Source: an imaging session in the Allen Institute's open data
# When the mouse licks, most cells in a patch of motor cortex fall quiet

A mouse was asked to earn water with a single neuron in its motor cortex. It succeeded on all 143 completed trials, yet the experimenter's note reads "ctrl side no learning". The two statements fit together, because the chosen neuron's resting activity was already enough to bring the water.

The larger event was taking place in the surrounding cells. When the mouse went for the water, a group of 31 among 522 cells switched on, and the others abruptly fell quiet. For a moment, 6% of the cells produced 73% of the large calcium signals in the field. Their burst then faded while the others, having lost about four fifths of their large signals, stayed quiet. Three seconds after the reward the majority was back. This handover also happened when the mouse licked and no water came.

## The circuit and the task

The cells lay 112 micrometres deep in primary motor cortex, which places them near the top of layer 2/3. In general, neurons in this layer combine sensory, thalamic and cortical input, excite one another, and drive the deeper cells that send commands to the brainstem and spinal cord. Local inhibitory neurons keep their firing sparse.

The mouse was a seven-month-old female, head-fixed and water-restricted. She carried the gene-editing enzyme Cas9, so "ctrl side" may mean the control side of an editing experiment. The records name neither an edit nor the calcium indicator, and the cell types are unknown.

Each trial began with a water port withdrawing out of reach and a tone. The brightness of one cell, the conditioned neuron, then drove the port back in 13 steps, with a limit of ten seconds. Once the port arrived, a lick released water. The next trial waited until the neuron had briefly gone dim. The task lasted 24 minutes, with short rest recordings before and after. In published work with this task, mice raise the conditioned neuron's activity within tens of trials while most nearby cells change little (Daie and colleagues, 2026, bioRxiv preprint).

Two measures appear below. Brightness change is a percentage of a cell's average fluorescence. A transient is a large, brief flash, at least half the cell's average brightness and far above noise, which probably marks a burst of spikes. The typical cell produced fewer than one a minute. All numbers come from this one session unless credited to other work.

## Licking hands the circuit to a few cells

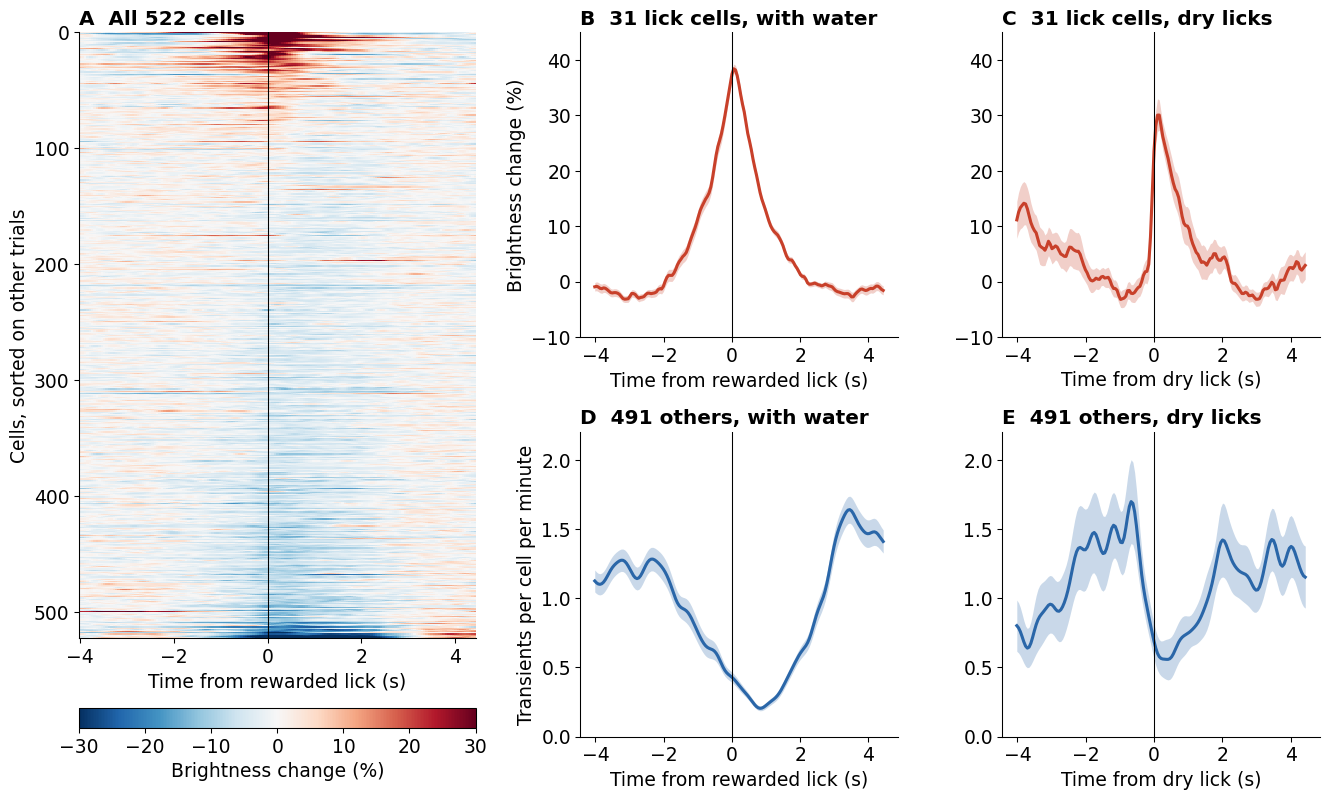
**1. Thirty-one cells dominate the moment of reward.** These cells, called lick cells here, brightened by more than 15% in the second around the rewarded lick (panels A and B). Their median rise was 23% and the largest was about 90%. Another 40 cells rose reliably but less. The response was repeatable: every strong responder picked from half of the trials responded again in the other half.

The lick cells went from 2.2 transients per minute just before a trial to 18 per minute at the rewarded lick. Their share of all transients rose from 9% to 73%. The average over the whole field was similar at those two moments, about 1.5 per cell per minute, but the balance was fleeting. A second later the burst had faded, and the field's total was down by about three fifths.

Most lick cells were recruited together. Timed from the moment the rest of the group switched on, 27 of the 31 reached half strength within about a third of a second. The other four followed after 0.5 to 0.9 seconds, and may belong to a later part of the action, such as drinking. Any posture or paw movement that regularly accompanies licking could also drive these cells.

**2. The other cells lose 82% of their transients.** The remaining 491 cells fell from 1.41 transients per minute before the trial to 0.25 shortly after the reward (panel D). The loss is nearer two thirds if smaller flashes are counted, or if the reference is the average over the whole task. The decline began during the port's approach, was deepest 0.8 seconds after the rewarded lick, and ended at about three seconds. It outlasted the recorded licking, which typically stopped within half a second.

The quieting appeared on 89% of trials and in every third of the session. It was also widespread. Among the 214 of these cells that were active enough to judge, 81% dropped below half their own average rate.

Brain movement is the obvious rival, since licking can shift cells through the plane of focus (Ryan and colleagues, 2020, Journal of Physiology). It did so here, changing a typical cell's brightness by about 2%. That makes the faintest responses doubtful, but it is a tenth of the lick cells' response. Cells that the shift brightened lost as many transients as cells that it dimmed, and the quiet persisted after the focus had returned. The loss was also the same with or without allowance for the glow of surrounding axons and dendrites.

This balance contrasts with the mouth region of premotor cortex, where only 15% of responsive pyramidal neurons were suppressed during licking in one electrical study (Giordano and colleagues, 2023, Journal of Neuroscience). The methods differ, but the patch imaged here may be mostly concerned with something other than the tongue. One possible mechanism is that licking recruits local inhibition, which only strongly driven cells escape. Another is that the mouse holds its body still to drink, removing the input that keeps most cells active. The fine fibres between the cells dimmed by about 3% after reward, which would fit either account.

**3. The handover does not need a reward.** On 24 recorded occasions the mouse licked the port between trials, when no new water was delivered, although a trace may have remained (panels C and E). All 31 lick cells brightened, by an average of 20%, compared with 31% for rewarded licks. The other cells halved their transient rate, from 1.37 to 0.67 per minute (p = 0.006 against randomly shifted times).

Three trials gave the opposite test. The port arrived, but the mouse left it for three to five seconds before collecting. During those waits the lick cells were quiet and the majority was active. The handover came when the mouse finally licked.

The action therefore matters more than the mere presence of the port, and a motor signal or sensation from the mouth is the likely trigger. Water may still add something, because rewarded licks brought a deeper and longer quiet. They were also longer bouts, typically four contacts against two.

## As the port comes and goes

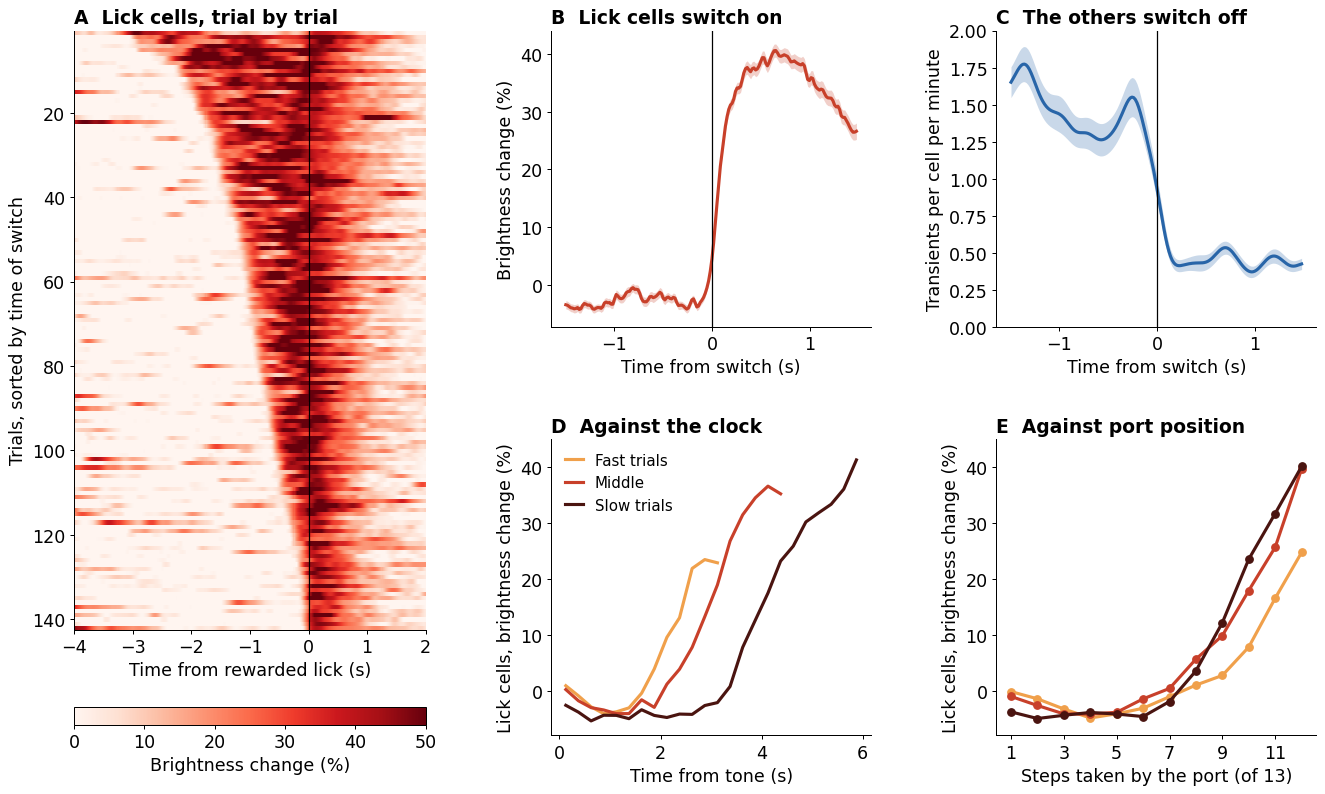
**4. The handover is a sudden switch, made as the port draws near.** Averaged over trials, the lick cells seem to climb for a second or more. On single trials they jumped, making most of their rise in about 0.3 seconds (panels A and B). What varied was the moment of the jump, typically one second before the rewarded lick and ranging from 0.2 to 2 seconds on most trials. At that same moment the other cells lost about two thirds of their transients (panel C).

Because the port's speed varied, elapsed time can be separated from distance. In the fastest third of trials the port arrived after about 2.8 seconds, and in the slowest third after 5.4. The lick cells' average rise came correspondingly later, passing 15% at about 2.5 and 4.0 seconds (panel D). Against position, the curves lie much closer, and the switch typically came at the tenth or eleventh step (panel E). Position predicted 42% of the variance in the group's activity on held-out trials, and elapsed time predicted 29%. Position was the better predictor for 28 of the 31 cells.

Time still played a part. On slow trials the cells reached a given level one or two steps earlier. For the quieting of the majority, time and position predicted about equally.

The cells probably follow the mouse's response to the port. The time left until the tongue first touched it predicted their activity better still, at 50%. The switch came about 0.7 seconds before that contact, against a tenth of a second for dry licks, and the small brain shift that accompanies licking began with it. The likely explanation is that the mouse senses the approach and begins licking at the air, which the contact sensor would miss. In the published apparatus, a pole on the port provides such feedback through the whiskers. Consistent with this, the tongue touched the port before its final step on 59% of trials.

The field therefore carried a coarse, widely shared signal that the port was getting close. The whole population accounted for 52% of the variance in port position on held-out trials, and the best five cells alone for 51%. Yet the remaining cells still gave 44%, and the background glow between the cells gave 48%. The conditioned neuron, which was moving the port, gave 1% or less. After the first second of a trial, the population barely distinguished among the first seven positions.

**5. The port's withdrawal strongly excites about one cell in a hundred.** When the port pulled away to start a new trial, only five cells brightened by more than 10%. One was exceptionally dependable. It peaked at about 140% a third of a second after the withdrawal began, and rose on 99% of trials. Its response was as large in the last third of the session as in the first.

This cell began to rise about 0.1 seconds into the withdrawal, shortly before the tone at 0.18 seconds. It showed no comparable response to the small forward steps. The fast withdrawal is therefore its probable trigger, perhaps through whisker contact, motor noise or a flinch. Meanwhile the majority briefly lost about a third of its transients, although that dip may partly reflect brain movement. The start of a trial thus produced a very sparse signal and no general burst of excitation.

## One group persists at rest and the other dissolves

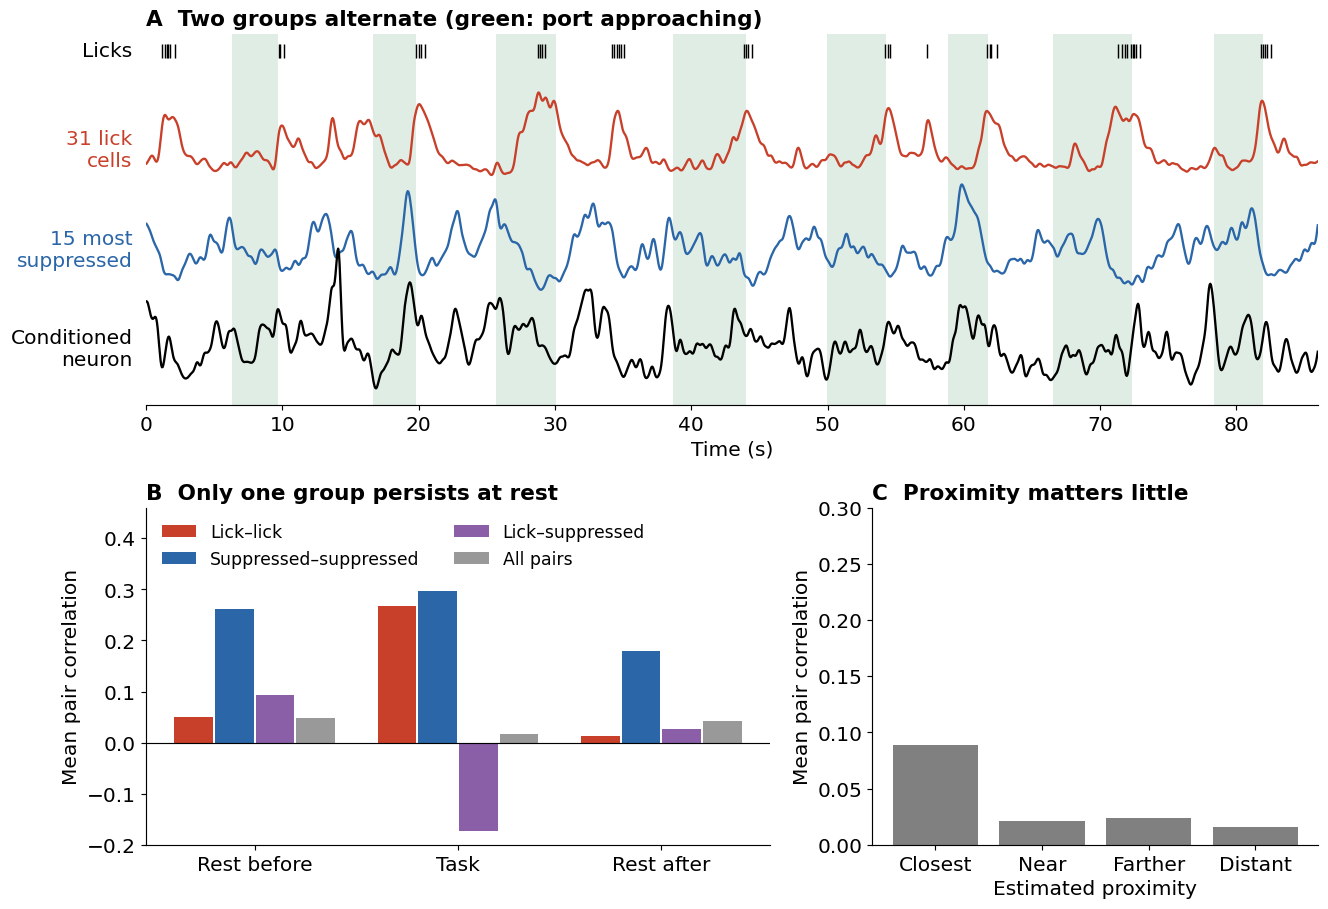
**6. The most suppressed cells form a standing group, linked to the conditioned neuron.** Fifteen cells dimmed by more than 15% during licking. For the rest of the time they rose and fell together in frequent waves, alternating with the lick cells (panel A). During the task, pairs within this group had a mean correlation of 0.30, and pairs of lick cells had 0.27. Pairs drawn across the two groups had −0.17, partly because the groups are defined by opposite responses. The average pair in the field had only 0.02.

Rest separated the two groups (panel B). The suppressed cells stayed correlated, at 0.26 before the task and 0.18 after it, well above randomly drawn groups. The lick cells fell to 0.05 and 0.01, no more than ordinary pairs, and they produced few transients. The opposition between the groups disappeared too. The rest recordings lasted under 90 seconds each and were less well aligned with the cells, but the contrast held among well-aligned cells.

The lick cells therefore seem to be united by an input that arrives with the action. The suppressed cells share a drive that is present without any task, possibly related to arousal or small body movements. The loss of opposition at rest counts against two groups that constantly inhibit each other, although the lick cells may then have been too quiet to inhibit anything.

The conditioned neuron was tied to the standing group. Twenty-five cells correlated with it above 0.2, whereas time-shifted comparisons rarely exceeded 0.08 for any cell. Nine of the 15 suppressed cells were among these partners. The partnership existed before the main run of trials: their mean correlation with the neuron was 0.30 at rest beforehand, 0.26 in the task and 0.35 afterwards. About half of the task value, but none of the resting values, was shared with background glow and focus shifts. The neuron was also an imperfect member of the group. It brightened by about a fifth at the rewarded lick and only then dropped, to 13% below its pre-trial level.

Proximity explained little of this structure (panel C). Nearness could be judged only indirectly, from how much background the cells shared. The closest pairs correlated at 0.09, some of which may be spilled light, and all more distant classes lay near 0.02. Lick cells formed 8 neighbouring pairs where chance predicts 13. They were therefore not tightly clustered, although this measure would miss broader territories.

## A perfect score required no learning

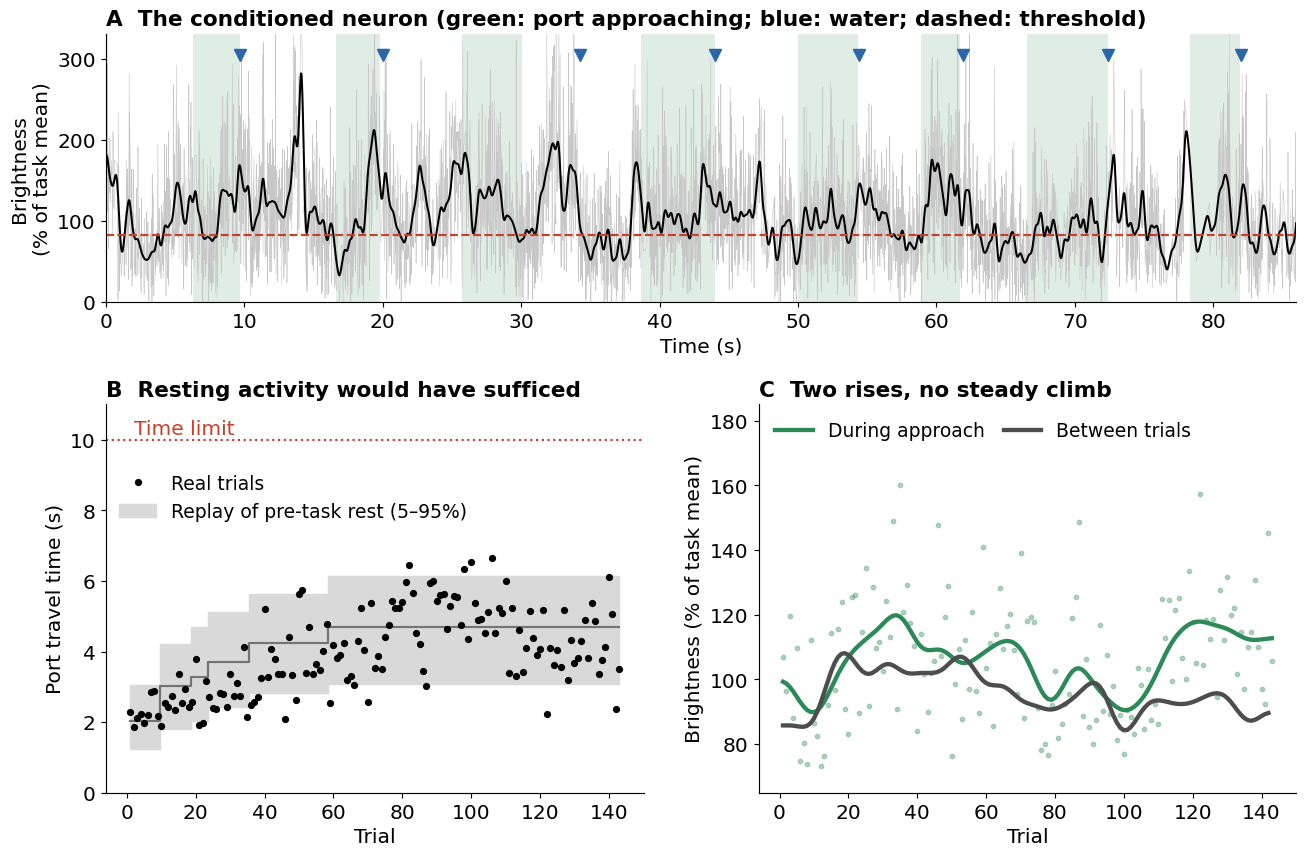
**7. The conditioned neuron could win without changing.** This cell fluctuated continuously, unlike the many cells that gave rare, isolated flashes. The threshold for moving the port sat near its median resting brightness, as is usual in this task. Its signal was above that level 56% of the time, both in the task and in the rest just before it (panel A). Its control was real: at a fixed difficulty, its brightness correlated with port speed at 0.82 across trials.

The experimenter made the task harder five times, until the same speed needed 3.2 times as much signal above threshold. Median travel time lengthened from 2.2 to 4.5 seconds, but never approached the limit. When the neuron's resting activity from before the task is replayed through a model of the port, it completes every trial at the hardest setting, in a median of 4.7 seconds (panel B). Even a steady signal at the cell's average brightness, with only measurement noise added, takes 4.8 seconds. Extra activity could bring water slightly sooner, but was never needed to get it.

The neuron showed no steady climb over the session (panel C; rank correlation with trial number 0.11). Some observations nevertheless argue against a flat verdict of no learning. Its brightness during the approach rose by 19% from the first 18 trials to the next 22, a rise matched by only five other cells. It also rose by 12% between trials, so that change was only partly specific to the task. In roughly the last 30 trials, the neuron was 24% brighter during the approach than between trials, compared with 8% in the first 75. At rest afterwards it was 32% brighter than just before the task.

Each observation has a rival explanation. Between the two rises the improvement vanished for about 35 trials, and travel time slowed to 5.3 seconds. This slump overlapped the greatest drift in focus, although recovery came about seven trials after the focus returned. It also coincided with unexplained signals on a spare sensor, and began five trials after the reward was enlarged, with the water valve open a third longer from trial 71 onwards. The periods compared were singled out after the fact. And the rest after the task was livelier in general, with the majority's transient rate up from 0.72 to 1.22 per minute. Modest learning is possible, but changes in reward, in the animal's state and in focus could account for much of it.

The simplest explanation for the weak learning is that the mouse never failed and had little to gain. This session therefore cannot show that the circuit was unable to learn, which matters if it is used as a control for a genetic manipulation.

## What remains open

In this mouse, a patch of upper layer 2/3 switched abruptly between two patterns. In one, many cells fired occasionally and a small standing group fluctuated together. In the other, which accompanied licking, a different small group fired hard while most cells quietened, and the quiet outlasted the burst. The neuron chosen to control the port shared part of its fluctuation with the first pattern, and its ordinary activity was enough to earn every reward.

Why the majority quietens is unresolved. No measure of paws, whiskers or pupil was available, so inhibition within the cortex cannot be separated from a body that holds still to drink. The two accounts make different predictions. Under the first, identified inhibitory neurons should fire during the quiet period. Under the second, the quiet should also appear whenever the mouse becomes still without licking.

